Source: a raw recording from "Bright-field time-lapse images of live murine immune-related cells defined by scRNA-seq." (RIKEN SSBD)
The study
The depositors filmed single live mouse cells, then isolated each with an automated cell picker and profiled it by single-cell RNA sequencing, which gave its type. One set covers three cell lines (T cell, leukemia, hematopoietic progenitor), apparently imaged as a mixture (inferred from the file name); the other covers primary blood CD4+ T, CD8+ T and B cells.

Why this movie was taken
It is one of many recordings in a collection pairing the live appearance of a cell with its sequencing-defined type. This cell was assigned to the leukemia line. Greyscale transmitted light, Nikon Ti2-E, 20x objective, one focal plane; there is no fluorescent marker, and brightness is optical contrast that depends on focus. 30 frames, 1 min apart, 0 to 29 min. The field is a 32 x 32 µm crop, enlarged 4x (0.08 µm per pixel as shown), with fixed contrast. The crop appears to be re-centred on the cell, so travel cannot be read and surroundings may shift. Any other cell in view is of unknown type. No treatment or control is recorded; medium, temperature and substrate are unknown.

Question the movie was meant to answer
No specific question is recorded for this movie; what do the shape, outline and internal texture of this cell look like over 29 min, and do they change?

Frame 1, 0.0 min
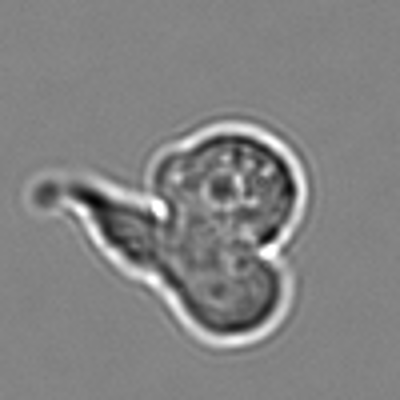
The subject is a single mouse leukemia-line cell, typed by sequencing after filming. White-cell lines of this kind grow loosely attached or in suspension. Their shape is set by a thin actomyosin cortex under the membrane: where the cortex contracts, it squeezes the cytoplasm, and where it weakens or actin polymerises, the surface pushes out as a bleb or pseudopod. In migrating leukocytes, these activities separate into a protruding front and a contracted tail, the uropod. With no treatment recorded, the movie samples the cell's own shape changes and internal texture at one-minute intervals.

At the start the cell is far from a resting sphere, so its cortex is probably under uneven tension. A granular lobe about 12 µm wide joins a smoother rounded lobe through a broad neck with a sharp cleft on one side, and a tapered process about 10 µm long extends from the flank to a small, round, blurred knob, which may be its tip or a particle it touches. The process resembles a uropod or retraction fibre, and the smooth lobe a pseudopod or large bleb, but one frame cannot give direction. The interior looks continuous between lobes, favouring one cell, though a tightly apposed neighbour is not excluded. Refractile granules, probably vesicles or lipid droplets, surround a ringed body about 3 µm across, perhaps a vacuole or nucleolus. The continuous outline suggests an intact membrane.

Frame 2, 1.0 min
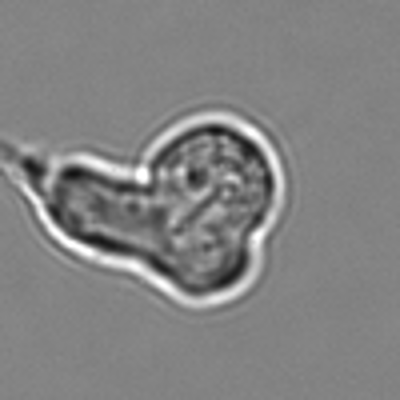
The cell is redistributing its volume between protrusions. Within one minute the tapered process has filled into a blunt, smooth-textured lobe about 7 µm wide, while the rounded lobe on the opposite flank has shortened by about 2 µm and its cleft has become shallower. The likely mechanism is cortical contraction around the shrinking lobe and main body, driving cytoplasm into the process where the cortex yields. Actin polymerisation could also push the process outward, and bright-field cannot separate the two.

This weakens my earlier reading of the process as a uropod or retraction fibre: it now behaves more like a growing pseudopod or bleb. A thin extension still continues from its end beyond the crop, so a tethered tail remains possible.

Granules stay mostly in the main body, suggesting that the nucleus and larger organelles have not followed the flow. A straight line about 5 µm long now crosses the interior, perhaps a nuclear fold brought into focus as the cell deforms.

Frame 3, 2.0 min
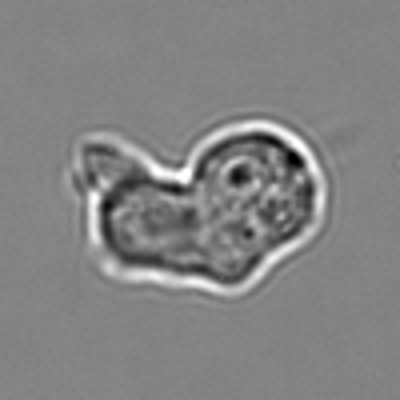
The cell is still retracting one protrusion while reshaping the other, so its cortex is being remodelled continually. The small rounded lobe has drawn further into the main body and its cleft has flattened to a gentle slope, consistent with continued cortical contraction there. The smooth lobe has lengthened little, so rapid filling has probably paused.

The thin extension at its end, which ran beyond the crop, now finishes in view as a faint, angular flap about 5 µm across. Its low contrast suggests little cytoplasmic thickness: probably an actin-rich lamella, or a tail slackening as it is reeled in. This shortening argues against a fixed tether; front and rear remain unresolved.

Granules still crowd the main body, and the sharp notch at the neck persists, perhaps a cortical constriction holding them back. The ringed body is crisper and the straight line is gone, so that line was transient: a relaxed fold or a structure leaving focus.

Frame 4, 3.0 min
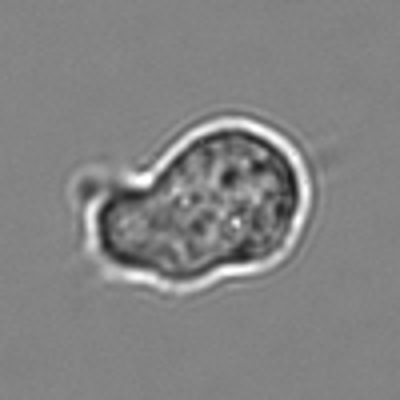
The cell is merging its granular body with the smooth lobe, so the neck no longer acts as a firm barrier. The notch has opened into a gentler shoulder and shifted about 3 to 4 µm toward the lobe's tip, and granules now reach the lobe's base. The bulge on the opposite flank has shifted the same way, leaving a shallow dent. Contraction behind the body, with relaxation of the neck cortex, could push the contents forward; alternatively, the lobe is being drawn back into the body. The cell's overall length falls by only about 1 µm, and re-centring hides which end moved.

The thin flap is gone, and a blurred knob about 2 µm wide shows where it stood. The flap may have collapsed into it, which favours a retracting or folding extension over an advancing lamella. The knob's blur and pale halo also recall the one beside the process at the start, however, so it may be a separate particle uncovered as the flap withdrew.

The ringed body has lost its crisp rim, leaving a dark spot, probably through tilt or defocus as the contents rearrange.

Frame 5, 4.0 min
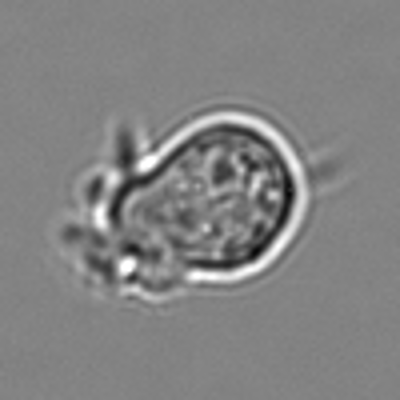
The cell is rounding up its main body while breaking one end into several thin protrusions. The smooth lobe no longer stands apart: the compact body is about 2 µm shorter, and the dent on its flank has straightened. This favours the lobe being drawn back into the body over contents being pushed into it, probably by cortical contraction.

Around the former lobe, the cell now carries a finger about 3 µm long, a small knob and a cluster of low-contrast folds, and the nearby bulge has become a thin flap without a firm edge. Actin-driven ruffles and filopodia would explain these, as would surplus membrane buckling as the lobe emptied. Re-centring hides whether this end is advancing.

A faint process at the opposite end, barely visible a minute ago, is clearer, possibly a retraction fibre. That would suit a ruffling front and trailing rear, but is tentative. The body's smooth, continuous rim elsewhere argues against generalised blebbing.

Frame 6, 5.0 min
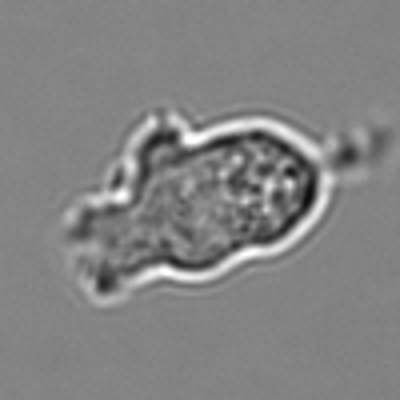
The cell has reversed its rounding and stretched along one axis, probably by contracting around its girth while one end protrudes. Its body, excluding the thin rear process, is now about 20 µm long, up from 16, and 2 to 3 µm narrower. The ruffled end has filled into a broad, fork-tipped lobe, and a second blunt protrusion has risen on its flank. Filling favours active protrusion over my passive alternative of membrane buckling as the lobe emptied.

The contents have sorted too: coarse granules crowd the opposite end, leaving a finer-textured middle that may hold the nucleus. A shallow waist on one flank lies near this boundary, perhaps a local cortical constriction.

The process at the granular end is now a darker, beaded tail reaching about 5 µm from the body. In migrating dendritic cells, lysosomes gather at the uropod [PMC8184920], so granules at this end strengthen the ruffling-front, trailing-rear reading. Re-centring still hides whether the cell is travelling.

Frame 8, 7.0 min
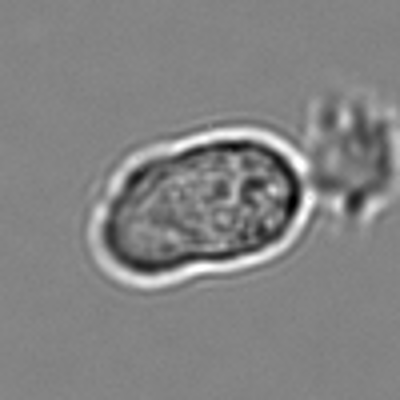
The cell is withdrawing its former front and consolidating its body, while a ruffled structure spreads from the pole I had called the rear. Within the first minute the fork-tipped lobe became one blunt end and the flank protrusion tapered to a knob; a minute later both were absorbed, leaving a smooth, bean-shaped body about 17 µm long. Cortical contraction with loss of protrusive actin would explain this.

Meanwhile, the beaded process fanned out, and now forms a frilled, low-contrast structure about 9 µm broad that reaches the crop edge, joined or closely apposed to the granular pole. This weakens my retraction-fibre and trailing-rear reading: a passive tail should not widen this way. Probably the cell has shifted actin-driven protrusion to this pole, perhaps reversing polarity. The coarse granules still gather there, so organelle position has not followed any such switch. Unfolding slack membrane, or a separate neighbour or fragment drawn into the crop by re-centring, remains possible.

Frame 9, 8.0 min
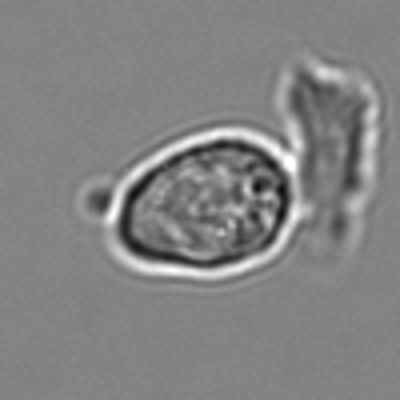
The cell is rounding up while the thin structure at its granular pole spreads into a broad sheet. Its body shortens by about 2 µm and loses most of its flank dents, becoming a blunt egg shape, as expected if cortical contraction persists. The sheet has lengthened from about 9 to 16 µm, roughly the body's own length, and lies across the pole with visible contact. Its low contrast and lack of granules suggest a thin, organelle-poor lamella, probably spread by actin polymerisation or by folded membrane opening out. Neutrophil-like HL-60 cells build such free-standing sheets without a surface to shape them [PMC5614560]. That supports active protrusion here, but its own bright margin and the cell's unbroken rim between them keep a separate neighbour or fragment possible.

At the opposite pole the cell now touches or overlaps a dark knob about 2 µm wide. Its blurred centre and pale halo match the knob beside the process at the start, so a separate particle is more likely than a small bleb or a remnant of the withdrawn front. Coarse granules, including a dark vacuole-like body, remain packed beside the sheet without visibly entering it, so organelles still have not followed the proposed polarity switch.

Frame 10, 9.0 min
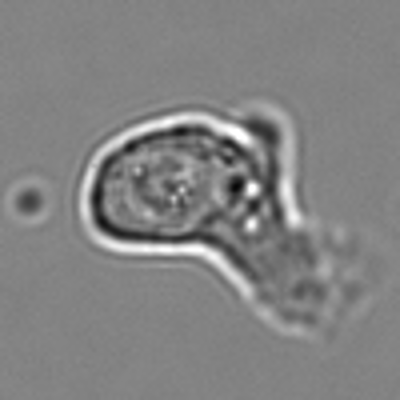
The cell has opened its granular pole into a broad lobe about 10 µm long, which frays into thin, low-contrast folds. The body's outline now runs unbroken along one side into this lobe, and a dark vacuole-like body and two refractile granules sit at its base. This strongly favours the sheet being the cell's own lamella over a neighbour or fragment. Its far arm has shrunk to a narrow flap against the body, so protrusion is probably concentrating at one end, with cortical contraction supplying cytoplasm.

At the opposite pole the small knob now stands clear as a round body, with a gap of about 3 µm and no visible tether. It looks the same as the knob beside the process at the start, so it is probably a particle the cell had been touching; a shed membrane fragment is less likely. If it is stuck to the substrate, the cell body has moved about 3 to 4 µm toward the lobe in a minute, supporting reversed polarity, but it could equally be drifting.

A finer-textured oval, probably the nucleus, stays in the rounded body, with the granules and the dark body between it and the lobe.

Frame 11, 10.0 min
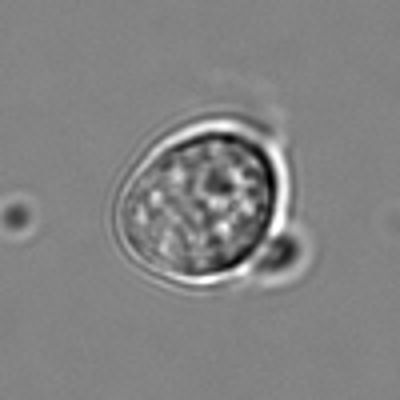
The cell has lost its new lobe and rounded up, its most compact shape so far. Including the lobe it spanned about 22 µm a minute ago; it is now roughly 14 µm across with an almost smooth outline. Loss of protrusive actin with cortical contraction all round would explain this, as would weakened adhesion letting cortical tension round the cell. The lobe itself therefore did not last as a front.

Where the lobe stood, a dark knob about 3 µm wide touches the body, probably a remnant of the lobe or a bleb. A very faint arc nearby may be residual thin lamella.

Granules now appear throughout the body, and the oval I called the nucleus is no longer distinct. The contents may have mixed, but rounding thickens the cell, so the focal plane may cut a different layer.

The separate particle lies about 7 µm from the cell edge, and about 2 µm farther from the body's centre than a minute ago. Shrinkage alone would not shift the centre, so either the particle is drifting or the body has moved up into the lobe as it withdrew.

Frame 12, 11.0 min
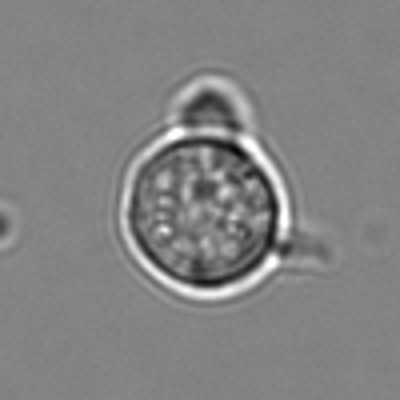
The cell completes its rounding while pushing out a new protrusion, so cortical tension is now probably high and more even, with local weak points. The egg-shaped body has become a near-sphere about 13 µm across, its rim evenly sharp nearly all round. From this body rises a smooth, granule-free dome about 6 µm wide and 4 µm tall. The cell's rim continues, dimmer, beneath its base, as expected of a bleb, where pressure lifts membrane off the cortex. The dome lies near last minute's faint arc, however, so residual lamella may instead have contracted or come into focus.

The dark knob has thinned into a process about 4 µm long with a dark base. This favours a cell-attached remnant, perhaps a retraction fibre, over a simple round bleb.

Granules and the dark vacuole-like body remain in the sphere. Mitotic rounding is conceivable, but no chromosome plate is visible. The separate particle is 1 to 2 µm farther away although the cell barely shrank, and a very faint, out-of-focus body on the cell's other side has come nearer by a similar amount. Two bodies shifting together favour travel of the cell, toward the side where the lobe stood, over drift of one particle; a common drift of both is not excluded.

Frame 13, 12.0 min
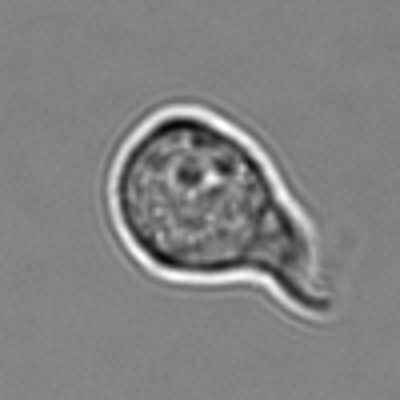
The cell breaks its symmetry again, giving up the near-sphere for a teardrop about 21 µm long. The smooth dome is gone and its site is now rounded cell edge, as expected of a bleb whose cortex reassembled and pulled the membrane back, which elsewhere takes 1 to 2 minutes [PMC4632591]. Meanwhile, the small side process has probably filled into a cone about 6 µm wide at its base, drawn into a curved tail. The dark central body keeps roughly its place in the cell, which makes wholesale rotation of the dome into this position less likely. Pressure from the contracting cortex could have filled the process, or an attached tip could be drawing the cell out. A uropod is less likely: the faint out-of-focus body beyond the cone is 1 to 2 µm nearer to the cell body than a minute ago, so, if it is fixed, the cell is moving toward the cone.

A curved boundary separates the cone from the finer-textured round interior, perhaps the edge of a large nucleus held back from the narrow end. If so, the dark bodies inside it could be nucleoli, weakening my vacuole reading, although at 9 min the dark body lay outside the presumed nucleus. This rapid loss of roundness also argues against mitotic rounding.

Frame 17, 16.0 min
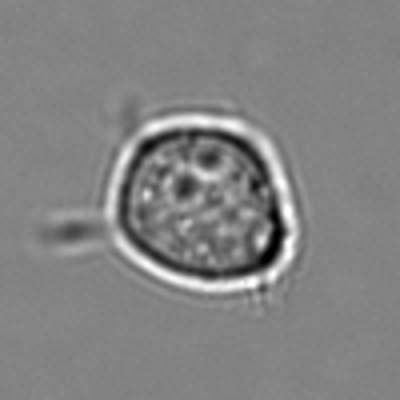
The cell has run through another full cycle of protrusion and retraction. In the first two minutes its tapered tail frayed into thin folds, then opened into a broad lobe about 7 by 9 µm, so the uropod reading of that tail was probably wrong. The lobe then shrank to a hook whose interior was continuous with the body, and within a further minute it was gone, leaving a cell about 14 µm across. Actin polymerisation or pressure-driven filling could have built the lobe; cortical contraction probably withdrew it. A thickened dark rim and small frayed folds mark its site, perhaps surplus membrane.

A process on the opposite flank was already faintly visible while the lobe was at its broadest and lengthened to about 6 µm as the lobe withdrew, so protrusion there did not wait for the retraction. It may be a new protrusion or a retraction fibre, lying off the focal plane.

The two dark bodies stayed about 3 to 4 µm apart and never entered the lobe, and a curved boundary again separated them from its base. This fits nucleoli within one large nucleus, which may have turned slightly, but a dark body lay outside the presumed nucleus at 9 min, so vacuoles are not excluded.

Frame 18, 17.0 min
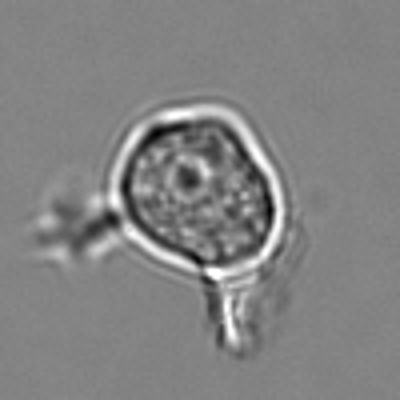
The cell is protruding again while its body contracts slightly, this time through thin structures at two sites. Beside the withdrawn lobe, the small frayed folds have given way to a ridged process about 6 µm long, with faint folds spreading up the adjoining flank. The thickened rim there has thinned, so surplus membrane may be unfolding, though actin polymerisation into a ruffle or fin-like lamella would explain such rapid extension better. Little cytoplasm has entered: the process lacks granules and the cell's rim runs almost unbroken across its base, unlike the earlier filled lobes.

Across the cell, the blurred process has gained a dark stem joining the rim and a ragged, branched end. This widening weakens the retraction-fibre reading and favours a folded protrusion, partly off the focal plane. Neither site is yet a dominant front.

One presumed nucleolus is now crisply ringed while its partner has faded, consistent with the nucleus tilting; the ring resembles the one seen at the start.

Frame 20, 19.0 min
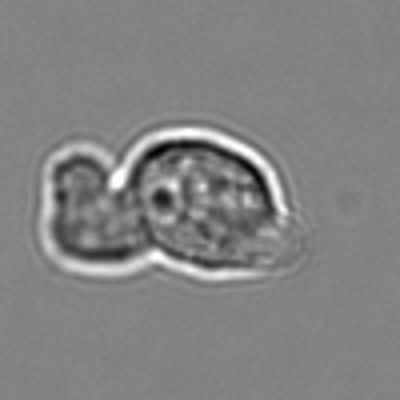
The cell tips the balance between its two protrusion sites, for now: the branched process has become the dominant lobe while the opposite end subsides. It first widened into a thin, folded sheet, then within a minute filled into a smooth-rimmed, two-bulged lobe about 8 by 10 µm. The bright cell edge across its base has largely disappeared, and the outline now runs continuously around both parts, so cytoplasm has probably flowed in. Sheet first, filling second suggests actin-driven spreading followed by contraction-driven flow, though bright-field cannot separate these forces.

At the other end, the ridged process gave way to a granule-free dome about 5 µm wide, which then shrank to a faint, wrinkled cap, as expected of a bleb being retracted.

The ringed, presumed nucleolus now lies near the lobe's neck, behind a curved dark boundary. The nucleus has probably shifted toward the new lobe but not entered it, as with the earlier lobe. A faint out-of-focus body beyond the subsiding end has fallen 2 to 3 µm farther behind the cell body in two minutes. If it is fixed, the cell is moving toward this lobe.

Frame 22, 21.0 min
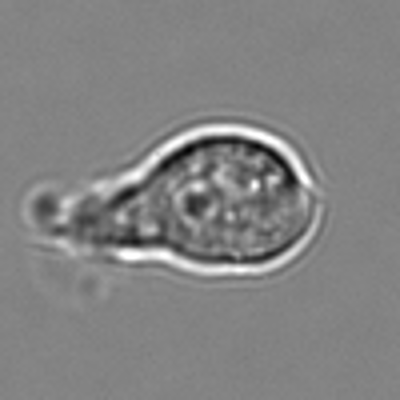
The cell has abandoned its dominant lobe and remade that end as a tail-like cone. Within a minute the two-bulged lobe collapsed to a dark spike about 4 µm long, probably by contraction returning its cytoplasm to the body. A minute later this end was a granule-bearing cone about 7 µm long, so cytoplasm had flowed back in. The lobe's dominance was therefore brief, but protrusion resumed at the same end.

The opposite end did not simply subside: its wrinkled cap became a small, sharp-edged bulge, then a smooth rounded end with a faint inner arc. A bleb whose cortex is reassembling would explain this. A smooth front and tapered rear is possible, but the earlier teardrop soon gave way to a lobe.

The ringed, presumed nucleolus stays about 10 µm from the rounded end, suggesting that the nucleus remains with the body. A dark knob now touches the cone's tip. It matches the separate particle that left the crop on this same side around 11 min and reappeared at the edge a minute ago, so it is probably that particle and not part of the cell. If it is fixed, the body has moved about 2 µm toward the cone in the last minute, which argues against the cone being a trailing tail.

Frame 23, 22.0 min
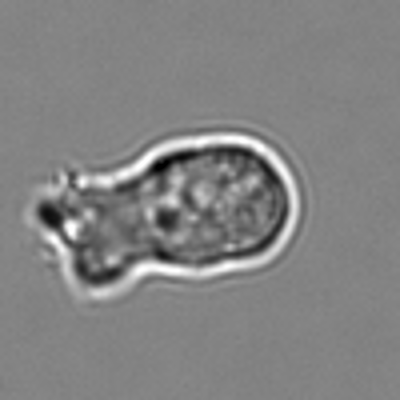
The cell has turned its tail-like cone back into a broad lobe, so my smooth-front, tapered-rear reading now looks wrong. The cone's far end has flared from about 5 to 9 µm wide, with a blunt corner bulging to one side and small frayed folds at the other. Faint, out-of-focus material lay beside the cone where the bulge now stands, so a thin sheet may again have preceded filling. The main body is 1 to 2 µm narrower, consistent with cortical contraction squeezing cytoplasm into the lobe, although actin polymerisation could also spread its edge.

The opposite end has kept its smooth rim and a trace of the inner arc, as expected if a bleb's cortex is reassembling there.

The presumed nucleolus sits just on the body side of a neck about 7 to 8 µm wide and still about 10 µm from the smooth end, so the nucleus probably again stops short of the lobe. The dark knob now abuts the lobe's edge; whether it belongs to the cell remains open.

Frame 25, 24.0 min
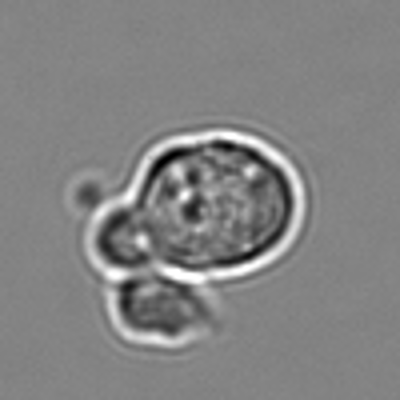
The cell is shifting its protrusion from one site to an adjacent one while it rounds up its body. Within a minute the frayed lobe became a smooth, blunt lobe about 8 µm long, and a faint fan with a dark stem appeared on its flank, on the side where the corner had bulged. By the second minute the first lobe had shrunk to about 5 µm and the fan had become a sharply edged, textured lobe about 9 by 6 µm. This repeats the earlier sheet-first, filling-second sequence, probably actin-driven spreading followed by inflow of cytoplasm. A bright rim still crosses most of its base, however, so its connection may be narrow, and movement into focus could mimic filling.

The body, now wider, probably regains cytoplasm from the shrinking lobe. The presumed nucleolus lies farther from the neck, with smaller dark bodies visible nearby, consistent with the nucleus rounding or tilting.

A blurred body now sits beside the smaller lobe. If it is the dark knob seen earlier, it is more likely a separate particle.

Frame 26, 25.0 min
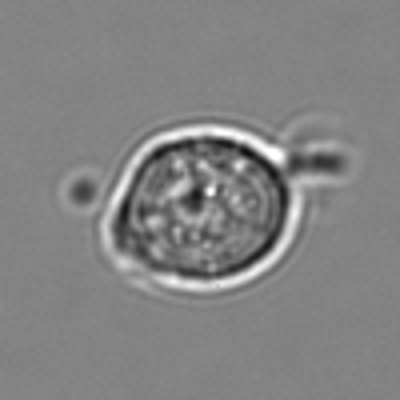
The cell has taken back both neighbouring lobes within a minute and rounded up, so the shift of protrusion to the adjacent site did not last. Cortical contraction with loss of protrusive actin probably returned their cytoplasm: the body is about 1 µm broader across its short axis. Only a blunt corner with a blurred, weakened rim and faint folds marks their site, perhaps surplus membrane. The textured lobe could instead have swung out of focus, but no stump remains, so pinching off seems less likely.

Across the cell, a dark, narrow process about 5 µm long now projects from the rim, with a very faint arc beside it. Similar stems earlier preceded thin sheets and lobes, so this may be the next protrusion; a retraction fibre is also possible.

The presumed nucleolus stays near the body's centre while nearby granules have rearranged, suggesting internal flow or tilting. The dark knob now stands clear of the cell without a visible tether, strengthening the separate-particle reading.

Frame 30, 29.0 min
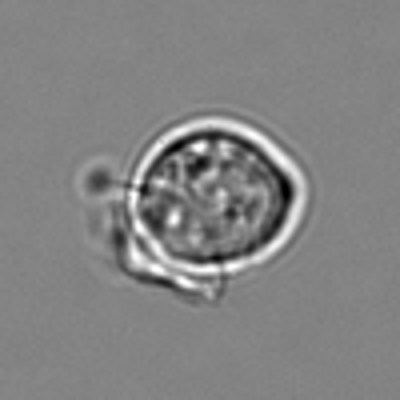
The cell has run one more rapid protrusion cycle, then switched protrusion to the opposite flank. The narrow process spread within a minute into a folded lobe about 6 by 9 µm. It then shrank to a blurred cap with the rim opened at its base, and was gone a minute later, probably through actin-driven ruffling followed by cortical contraction. So the stem did foreshadow a protrusion.

Across the cell, a faint arc and a small dark knob appeared at the rim. By the end, a folded sheet about 9 µm long hugs that flank, with the rim unbroken beneath it, suggesting little cytoplasm has entered. A fine thread now reaches the dark particle, probably a filopodium touching debris, since a body of this appearance was present at the start; an unseen tether coming into focus is not excluded. The body drew 1 to 2 µm away from the particle while the lobe formed and shrank, then came about 2.5 µm nearer as the sheet appeared. It may have crawled toward each protrusion in turn, or the thread may have pulled the particle in.

The presumed nucleolus now lies about 2 to 3 µm from the cell edge among refractile granules; the nucleus may have turned, but a cytoplasmic vacuole is possible again. To the end, the cell keeps forming transient protrusions without a lasting front.

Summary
The cell repeatedly pushes out protrusions and withdraws them, probably through local actin assembly, cortical contraction and pressure-driven flow of cytoplasm. It began as a granular body with a rounded lobe and a tapered process (0 min), which filled and then merged with the body (1 to 4 min). It stretched to about 20 µm at 5 min, with coarse granules crowding one end, then shifted protrusion toward that granular pole (7 to 9 min). That lobe was lost, and by 11 min the cell was a near-sphere about 13 µm across, bearing a bleb-like dome and a thin side process.

A teardrop formed at 12 min on the side of the lost lobe, and a broad lobe followed there and was withdrawn by 16 min. Another lobe filled on the opposite side by 19 min, collapsed within a minute, and was succeeded at that end by a cone and neighbouring lobes (21 to 24 min). The cell was compact at 25 min, spread one more lobe, then ended nearly round with a folded sheet along one flank (29 min). No single protrusion became a lasting front. Re-centring hides absolute travel, but judged against a separate particle and a second faint body, the cell body shifted about 10 µm toward one side (8 to 17 min) and about 10 µm back (17 to 24 min), each time toward the side that was mainly protruding. This assumes those bodies are nearly fixed; their spacing across this path held, but one drifted about 3 µm sideways.

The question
The movie answers the question clearly for shape and outline, and partly for internal texture. The cell's shape changes strongly within minutes: bilobed at 0 min, elongated and forked at 5, nearly spherical at 11, bilobed again at 19, and compact with a side sheet at 29. The outline is smooth and sharp around the rounded body but faint and frayed at thin protrusions, and it stays continuous enough to suggest an intact membrane. The interior stays granular, but its granules rearrange and a ringed body is clear only at times (mainly 0, 2 and 15 to 20 min). One focal plane cannot separate true rearrangement from tilting or defocus. One cell cannot show whether this behaviour is typical of leukemia cells. In three other leukemia-line recordings, two cells ruffled as actively but kept one knob-like stalk at nearly all times, and the third changed shape only slowly, so this cell's switching of sides is not universal.

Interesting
1. Thin sheets preceded filled lobes (7 to 9, 18 to 19 and 23 to 24 min), though a sheet at 26 min shrank without clearly filling. Actin may spread a lamella that contraction then fills with cytoplasm; neutrophil-like HL-60 cells build pseudopods from free-standing sheets [PMC5614560]. Movement into focus could mimic filling. Confidence is moderate for the order and low for the mechanism. Second-scale imaging of actin and membrane reporters in three dimensions, with Arp2/3 or myosin II inhibition, would test it.

2. The ringed body repeatedly stopped at the neck of a lobe (19, 22 min). It may be a nucleolus, with the nucleus too large or stiff to follow the cytoplasm. Confidence is low, because a similar dark body lay outside the presumed nucleus at 9 min, and by 29 min it sat among granules near the cell edge, so a vacuole is possible. A live DNA dye with a nucleolar marker, imaged in three dimensions, would settle its identity.

3. The cell may crawl back and forth a few micrometres toward whichever side protrudes. A round particle of unchanging appearance, seen from 0 min, at 8 to 11 and again from 20 min, is probably one piece of debris and not a shed fragment; a thread reached it at 29 min. Confidence is moderate for one particle and low to moderate for the travel. Uncropped tracking with fixed reference beads and a membrane dye would test both.

